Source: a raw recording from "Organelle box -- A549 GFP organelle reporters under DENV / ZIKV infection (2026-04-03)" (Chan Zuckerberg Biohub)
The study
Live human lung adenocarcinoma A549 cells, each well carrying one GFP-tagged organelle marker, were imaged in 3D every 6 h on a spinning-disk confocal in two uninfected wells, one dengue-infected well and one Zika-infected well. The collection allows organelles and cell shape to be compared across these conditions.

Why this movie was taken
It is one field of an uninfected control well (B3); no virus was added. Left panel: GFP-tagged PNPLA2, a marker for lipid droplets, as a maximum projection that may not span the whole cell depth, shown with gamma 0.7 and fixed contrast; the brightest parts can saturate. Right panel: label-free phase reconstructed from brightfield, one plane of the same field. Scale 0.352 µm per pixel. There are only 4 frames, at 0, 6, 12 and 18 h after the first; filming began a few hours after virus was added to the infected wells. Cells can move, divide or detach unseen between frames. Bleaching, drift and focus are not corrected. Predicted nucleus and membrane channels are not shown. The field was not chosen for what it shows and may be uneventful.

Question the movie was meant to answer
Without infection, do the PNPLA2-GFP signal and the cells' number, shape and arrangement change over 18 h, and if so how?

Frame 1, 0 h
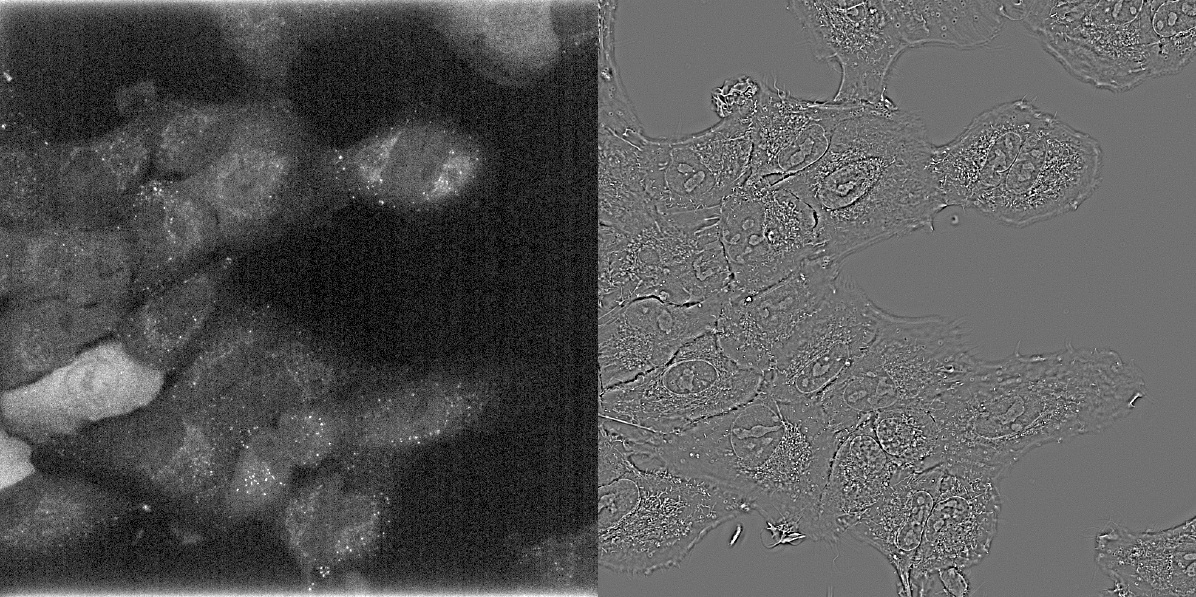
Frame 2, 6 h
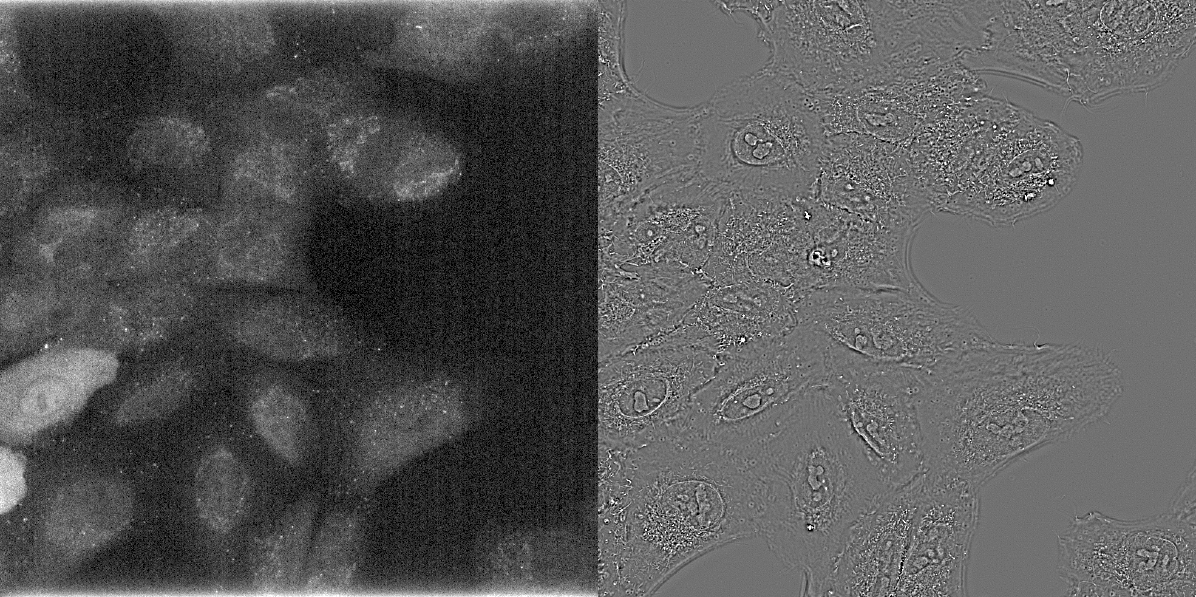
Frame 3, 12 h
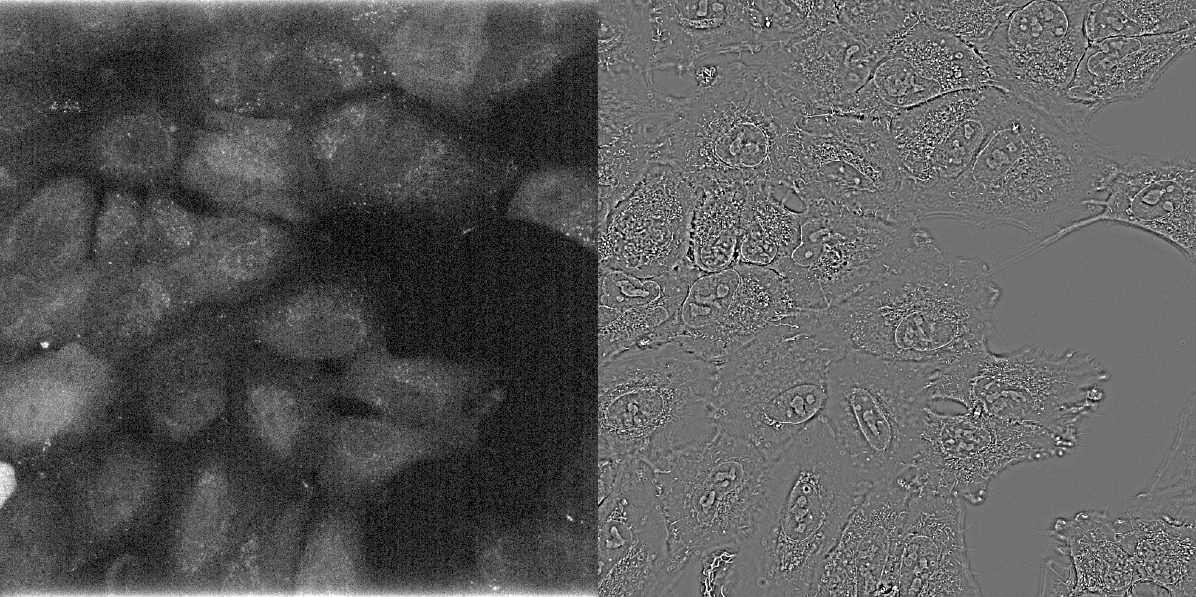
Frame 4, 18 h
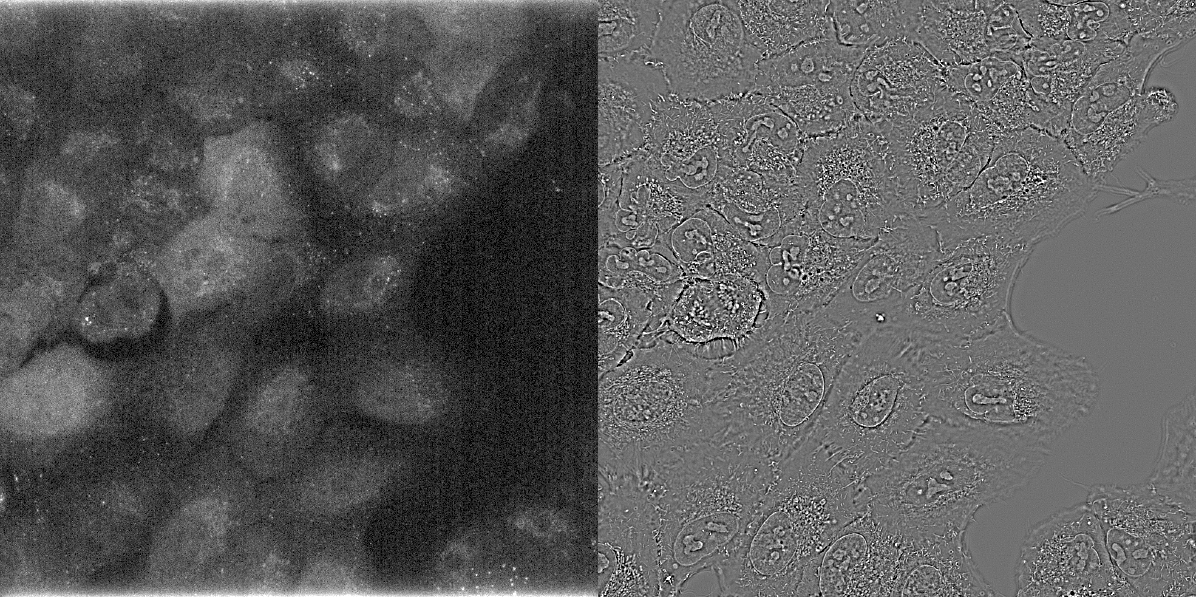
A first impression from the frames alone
Early loss of bright PNPLA2 puncta without a matching loss of diffuse signal. Seen: bright compact puncta fall to about a third per covered area by 6 h and stay low, while the typical diffuse level holds, as recorded in the notes along with similar declines in three other uninfected fields. Inference: lipase has left droplets, or droplets have shrunk, while total tagged protein is little changed. One explanation is recovery from the lipid or serum conditions around plating and mock treatment. The 0 h state may then be a transient high, with later frames nearer baseline. Fluorescence focus shared across the plate remains an alternative.

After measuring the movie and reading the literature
Bright PNPLA2-GFP dots fade in uninfected cells
In uninfected lung cancer cells, small bright dots of a GFP-tagged fat-digesting enzyme were about half as frequent or fewer after six hours in 4 of 4 uninfected fields and also fell in both infected-well fields, while the general glow hardly changed; whether the enzyme, its fat droplets, the cells' shape or the microscope's focus changed cannot be told from these projections.

PNPLA2 (ATGL) starts triglyceride breakdown on lipid droplets and is known to have both a droplet and a cytoplasmic pool. The tests that would name the cause here, a lipid stain, z stacks, other markers and a frame before 0 h, could not be run.

What is seen is firm. In the main field bright puncta fell from 5.6 to 2.2 per 1000 µm² of covered area by 6 h and stood at 1.7 at 18 h; raw counts were 146, 64, 61 and 55. The median cell signal stayed at 14-15 units, although the mean fell slightly. The loss is steeper for brighter puncta, 0.51-fold to 0.13-fold by threshold, and at 6 h affects upper and lower halves alike. Two of two matched cells fell.

It is not peculiar to this field. Four of four uninfected fields fell, as did one dengue-well and one Zika-well field, six of six in all from one plate; the dengue interval reaches 1.06. Decline is mostly graded, and the Zika field regained its puncta at 18 h alongside rounded, dying-looking cells. A comparison of infected wells only with their own 0 h frame could mistake this drift for a viral effect.

The cause is not settled. Constant background noise and held diffuse signal argue against bleaching. In the main field puncta do not widen as uniform blur of sufficient strength would make them. Phase contrast recovers after 6 h while puncta do not, and A3 fields lose puncta with little phase change. But a further test went partly against a purely punctum-specific change: away from puncta, at matched brightness, fine and coarse GFP contrast also fell at 6 h, and bright-cell edges softened in 4 of 4 measurable fields. Puncta widened in the Zika field, and phase granules per area dipped at 6 h in both B3 fields. Focus, axial sampling or flatter cells therefore contribute or may suffice. Because only a maximum projection of possibly incomplete depth, reduced in size, is available, the projection itself could have produced some or all of the loss.

I put a real decline of puncta at about 45%, focus or axial sampling at 35%, cell geometry or composition at 15%, and bleaching at 5%. Lipase detachment, droplet shrinkage and a plating or serum cause are inference; the record gives no handling details. Puncta coincide with phase granules only about twice as often as chance.

Published work shows nutrient-dependent ATGL localisation in perturbed cells; I found no report of this spontaneous drift. It is useful as a control warning and of modest biological interest.

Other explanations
1. Changed axial sampling or focus across the plate (about 35%). For: all six fields change together; contrast away from puncta and bright-cell edges soften; Zika puncta widen; phase contrast dips at 6 h in the main field (27.1 to 20.5) and B3_5 (27.9 to 20.9); the projection may not span the cell. Against: phase recovers by 12-18 h while puncta do not; both A3 fields lose puncta with little phase-contrast change (27.2 to 25.7; 25.2 to 25.6); widths are nearly stable in the uninfected fields (the largest class mean is 1.02), though widths describe only puncta still detected. A z-window missing puncta altogether is not tested.
2. Cell geometry or composition: spreading, flattening, division and migration (about 15% as main cause, probably contributes). For: coverage rises in all six fields, puncta are clustered, and softer edges and lower coarse contrast also fit flatter cells. Against: raw counts fall in the main and all three other uninfected fields, the non-clustered remainder falls, and 2 of 2 matched cells fall.
3. Bleaching (about 5%): disfavoured by the diffuse signal; a bound, non-exchanging pool is not excluded.
4. Display gamma, saturation: rejected (linearised, fixed contrast, saturated cells masked).
5. Virus: cannot be the common cause, since 4 of 4 uninfected fields show it.

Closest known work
Nearest opened: PMC11721518 (passages). Same: GFP-ATGL, with droplet localisation measured against nutrient state. Differs: oleate-loaded U2OS, imposed starvation and DFCP1 knockout. Left as new: only a descriptive decline of PNPLA2-GFP puncta in untreated A549 over 18 h, cause unknown.
PMC6989686 (passages opened): adipocyte ATGL is abundant in cytosol in the basal state and moves to droplets on forskolin or isoproterenol; same two pools, opposite direction.
PMC3669214 (passages opened): GFP-tagged PNPLA proteins have droplet and cytoplasmic pools in HeLa, and serum lipoprotein alters how endogenous ATGL delivery responds to brefeldin A; no untreated time course seen in those passages.
PMC7316345 (passages opened): HA-ATGL is mostly cytoplasmic plus droplet-associated; with ABHD5 co-expressed few droplets remain and both are mostly dispersed; overexpression.
PMC9881219 and PMC6611826 (not opened): droplet turnover and droplet-protein timing after perturbation.

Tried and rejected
Noise as cause: rejected (cell-free and inverted-peak controls). Area dilution: rejected by raw counts. A few rich cells as the whole effect: rejected. Uniform Gaussian defocus as the whole cause in the main field: disfavoured by widths, with an approximate noise model and detected puncta only; partial defocus remains, since sharpness away from puncta also fell. My first report claimed that phase granules do not fall: narrowed. Per area they fall at 6 h in the main field (56.6 to 36.8) and B3_5 (56.3 to 37.6), slightly in A3_5 (55.0 to 52.3), and recover later; the raw A3 rise reflects larger covered area. The compact-granular region (49 to 14) was not used as single-cell evidence because its cells cannot be matched. Nuclei were not segmented, so no per-cell counts.

